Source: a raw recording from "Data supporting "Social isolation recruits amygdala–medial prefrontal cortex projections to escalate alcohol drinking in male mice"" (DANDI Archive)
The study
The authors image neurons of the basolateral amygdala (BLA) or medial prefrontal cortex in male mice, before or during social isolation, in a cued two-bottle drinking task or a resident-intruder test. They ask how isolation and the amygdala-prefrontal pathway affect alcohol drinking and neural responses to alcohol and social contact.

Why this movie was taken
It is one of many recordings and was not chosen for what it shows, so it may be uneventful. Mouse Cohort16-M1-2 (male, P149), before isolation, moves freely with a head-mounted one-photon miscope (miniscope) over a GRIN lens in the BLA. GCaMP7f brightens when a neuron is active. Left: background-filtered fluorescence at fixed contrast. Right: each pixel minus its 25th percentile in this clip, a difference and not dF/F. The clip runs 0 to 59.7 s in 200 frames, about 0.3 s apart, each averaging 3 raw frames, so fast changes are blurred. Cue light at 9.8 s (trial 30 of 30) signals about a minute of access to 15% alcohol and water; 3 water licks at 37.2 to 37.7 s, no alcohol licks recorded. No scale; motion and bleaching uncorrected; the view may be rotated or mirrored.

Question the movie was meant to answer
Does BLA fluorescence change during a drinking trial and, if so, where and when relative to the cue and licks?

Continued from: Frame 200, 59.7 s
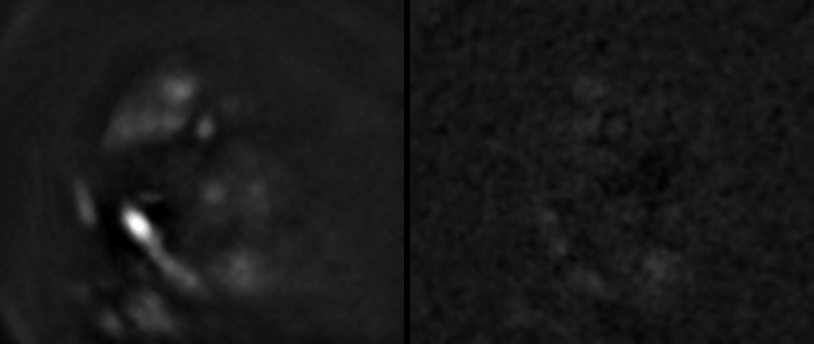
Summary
BLA principal neurons, restrained by local interneurons, signal the value of cues and tastes. Their spikes admit calcium, which brightens GCaMP7f; the signal falls when calcium export outpaces entry. In this trial, activity was sparse. Before the cue, two cells, one beside the small round source and one on the flank of the intense elongated source, rose together at 3.9 s and again at 6.9 s. An edge source, peaking near 7.8 s, and a mid-field patch joined that second rise. Three of these sites were already fading when the light came on at 9.8 s; the mid-field patch stayed raised and declined after 12 s.

One neuron, or a tight pair, then dominated. It was at its floor through 10.8 s, rose strongly by 11.4 s, peaked at 12.0 s, when the flank cell also rose, and was quiet by about 21.9 s. It fired again from about 30.3 s, peaking at 30.9 s, and from 48.6 s in two steps to a peak at 49.5 s. Each burst lit the same branching dendrites, which darkened within about 1 to 1.5 s of the peak, while the soma decayed with a time constant of about 3 s. By 59.7 s the cells were near rest. The intense source and its tail varied mostly as moving tissue would.

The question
The movie answers partly. BLA fluorescence clearly changes during the trial: before the cue at four sites, afterwards chiefly in one soma (peaks at 12.0, 30.9 and 49.5 s). Weaker changes appear in the flank cell at 12.0 s, the mid-field spot from 31.8 to 35.7 s, and the patch beyond the intense source's tail from 47.7 s. No abrupt population response follows the cue. The first burst begins 1.0 to 1.6 s after the light, but similar bursts about 20 and 39 s after it make a specific cue response doubtful. The second burst was almost gone by 36.9 s, and no site rose during or just after the licks, so no strong water response is visible; a weak or brief one could be missed. With no alcohol licks, alcohol responses cannot be judged, and one trial cannot establish cue coding.

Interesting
Four separated sites rose within about half a second of each other near 7 s, almost 3 s before the light. A shared drive, such as arousal, movement or expectation, is likely, but which one is unknown. I am confident of the timing and not of the cause. Video aligned to many trials would show whether it tracks behaviour or anticipates the cue.

The neuron's three bursts began about 18 to 19 s apart. In BLA slices, noradrenergic or Gq activation of parvalbumin interneurons makes them burst every few tens of seconds and can impose phasic firing on principal neurons (PMC8917207); repeated behaviour or chance would also do. My confidence in a rhythm is low. Longer recordings with video and pupil tracking, compared against shuffled burst times, would test it.

Each burst lit the same tree around the soma in the same place, and a similar pattern never appeared while the soma was silent, even during larger tissue shifts. I am fairly confident these are this neuron's dendrites. They darkened far faster than the soma, and the soma's decay rate barely changed although burst size varied about twofold. Slow somatic clearance, perhaps from a heavy sensor and calcium load, therefore explains the long tails better than tapering firing; another mouse in this dataset also shows decays of several seconds. Simultaneous electrophysiology, or evoked spike trains of known length in slices, would settle it.

